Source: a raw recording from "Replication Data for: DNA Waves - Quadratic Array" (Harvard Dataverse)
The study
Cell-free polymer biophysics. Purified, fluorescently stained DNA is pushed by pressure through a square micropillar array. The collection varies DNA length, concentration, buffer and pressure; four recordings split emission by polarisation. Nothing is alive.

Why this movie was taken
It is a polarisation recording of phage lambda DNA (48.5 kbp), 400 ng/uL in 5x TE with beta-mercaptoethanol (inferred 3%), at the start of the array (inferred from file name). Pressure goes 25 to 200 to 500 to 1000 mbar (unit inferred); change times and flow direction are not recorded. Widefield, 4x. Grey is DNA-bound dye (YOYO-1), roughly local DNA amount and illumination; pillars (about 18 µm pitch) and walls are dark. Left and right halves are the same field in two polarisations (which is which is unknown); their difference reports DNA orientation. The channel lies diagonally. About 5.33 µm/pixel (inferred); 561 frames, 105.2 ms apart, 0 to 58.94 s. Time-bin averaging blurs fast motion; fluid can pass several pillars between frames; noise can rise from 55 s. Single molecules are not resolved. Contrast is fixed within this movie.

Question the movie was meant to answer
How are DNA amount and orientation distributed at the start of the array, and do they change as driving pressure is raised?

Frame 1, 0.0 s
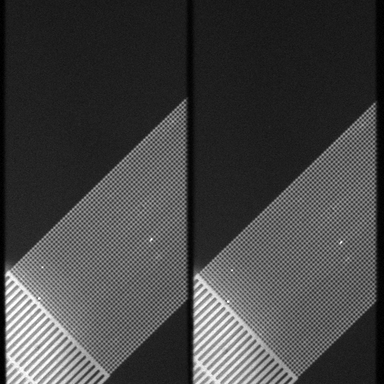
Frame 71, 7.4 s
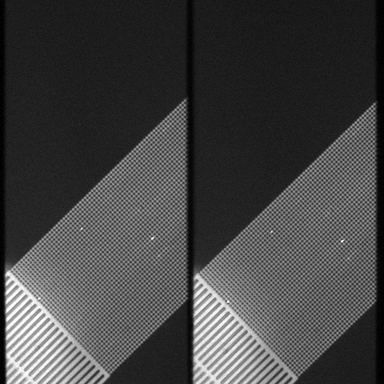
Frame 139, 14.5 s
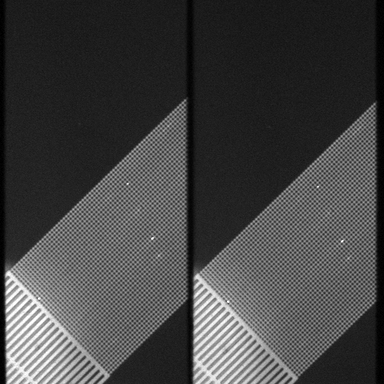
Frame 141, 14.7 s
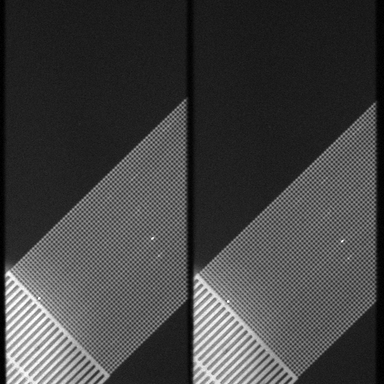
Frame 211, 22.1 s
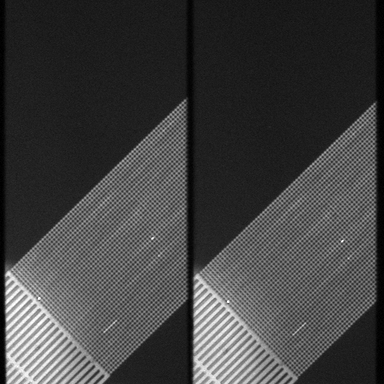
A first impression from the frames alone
Three stained particles use the same narrow lane, where a fixed DNA lane also forms. Seen: the particle travelling from 0 to 14.5 s, the one held near the entrance at 23.3-25.8 s and lodged downstream from 26.8 s, and the streak at 56.4 s all lie on one line along the flow, within about one pillar spacing by my reading of the contact sheets. The first particle starts slowly within about one to two spacings of where the second is later held, and the second lodges almost exactly where the first passed at 11.8 s. One of the fixed lanes at 16.8-22.1 s, and a bright patch at 30.3 s, lie on or beside this line. The notes treat these events as separate. Inference: particles may be fed from one inlet slot, or the lane may contain damaged or sticky pillars, or DNA held there may bias the path. With three particles, coincidence is possible but not comfortable. If real, some apparently spontaneous lanes are pinned by the device.

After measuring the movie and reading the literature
Three specks shared one lane, probably by chance
Three of about a dozen bright specks used the same narrow lane between pillars, which chance alone can explain, while the steady DNA-rich stripe lies one pillar row to the side and ends at a fixed spot already visible before the pressure was raised.

Two tests the claim needs could not be run: brightfield views of the pillars and inlet slot, and a repeat in another device. The one other movie did not repeat either part.

The reader claimed that three stained particles use one lane and that a fixed DNA lane forms there. I fitted the pillar lattice, summed the two polarisation halves and worked in units of pillar pitch.

The particle part is right: 3 of about 10-12 particles. The first holds row 6.03 +/- 0.02 for 14.5 s. The second enters at row 6.2, slips sideways to about row 7, is held near the entrance, runs in row 6.1 and lodges at row 6.5-6.7, u -18. The third runs at rows 6.0-6.7 and leaves at row 7.5. Each is present in both halves, so averaging or camera faults did not create it.

The DNA part is off by one row: row 5 is 6.5 SD against 2.2 for row 6. The lane existed before the second particle arrived, and a weak spot marks its end from the start.

Does the shared lane need a cause? Particles keep their lane, so only entry rows need explaining. With uniform entry a triple this tight arises in 8-14% of simulations, and in one inlet slot in 19-31%. The pattern was also picked after viewing. I favour chance; a biased slot is untested, as most of it is out of view.

One inference survives in narrowed form. In this movie, a blind search found four lane ends at 200 mbar, and 4 of 4 have a bright baseline spot in the same row within two pitches, against 4.6% of positions by chance. Against it: 4 of 5 testable dark sites have no lane, row 23 is below threshold in the summed data, and the mid-array movie gives 0 of 14. The baseline spots may also be early lanes rather than independent markers. That a partial blockage slows fluid upstream is inferred, since no obstacle is seen. The second particle lodged beside one site, but that is one event, and the first particle passed there unslowed.

The nearest paper opened is PMC10893274: flow regions return to the same places in a disordered array, with DNA-poor stagnant zones. PMC10603618 notes dead zones upstream of pillars. What remains as new is the match of DNA-rich lanes to fixed spots in a single square-array movie. The source paper could not be read.

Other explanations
- Biased feeding from one inlet slot (about 15%). For: three of about 11 particles; a slot centre at row 5.95. Against: expected by chance in 19-31% of cases; P2 shifted sideways in the gap before the array. Cannot be tested here because that slot lies mostly outside the field.
- Sticky or damaged pillars within row 6 (about 10%). For: P1 starts stationary at u -46.8 and P2 is held at u -48. Against: the positions differ by one pitch; no clear excess in row 6 at u -18 before P2 (z about 1.5); P1 is not slowed at u -18. No coherent column fault between u -50 and +6.
- DNA in the lane steers particles (below 5%). Against: the lane is one row away, and P1 was in row 6 before it grew.
- P2 created the DNA lane: excluded, as lane and site pre-date it.
- One particle seen three times: excluded for P1 and P2, since P1 ran on downstream before P2 entered; unlikely for P3, which appears upstream of P2's last position.
- Lanes are self-organised and not pinned: disfavoured here by the 4 of 4 match, but the mid-array result (0 of 14) keeps it open in general.
- Averaging, contrast or camera artefact: time-bin averaging smears particles along the flow and hides brief stops, but cannot place them in one row or create a lane; both halves agree. No spliced or exactly repeated frames.

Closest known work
- PMC10893274 (opened, keyword passages) is the nearest: same group, lambda DNA at 400 ug/mL in 5x TE, pillar arrays including a quadratic one. Same: stagnant zones and flow regions that reappear in the same places after pressure is turned off and on, so flow structure can be tied to place. Differs: those zones are DNA-poor and in a deliberately disordered array; the passages read say nothing of DNA-rich lanes ending at defects of a square array, or of particle paths. What is left as new: only the match of DNA-rich lanes to spots in one square-array movie.
- PMC10603618 (opened, keyword passages): states that dead zones form upstream of pillars in viscoelastic flow. No defects or particle lanes in the passages returned.
- PMC8838163 and PMC6102238 (not opened, abstracts): particle deposition and clogging in microfluidic pores; ordinary trapping, and in the second an interaction between neighbouring pores. No DNA solution.

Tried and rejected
- Uniform-entry simulation against a special lane: chance not excluded.
- Column-wide device fault near u -47 or -17: no coherent column signal.
- P1 slowing at the row-5 site: none.
- Row-6 deposit before P2 arrives: z only about 1.5.
- First automatic site finder at 25 mbar recovered rows 14, 23 and 28 but not row 5; the cell-level map found row 5.
- Dark baseline sites as lane ends: 4 of 5 testable have no lane.
- Same lane-end test in the mid-array movie: 0 of 14; several ends recur near rows 23, 31, 33 and 12 there, but share one subtracted baseline, so this is not counted as pinning.
- Dark anomalies in a check lie on the oblique field edge and were discarded.
- Not possible here: brightfield of the pillars and slot, repeat in a new device.

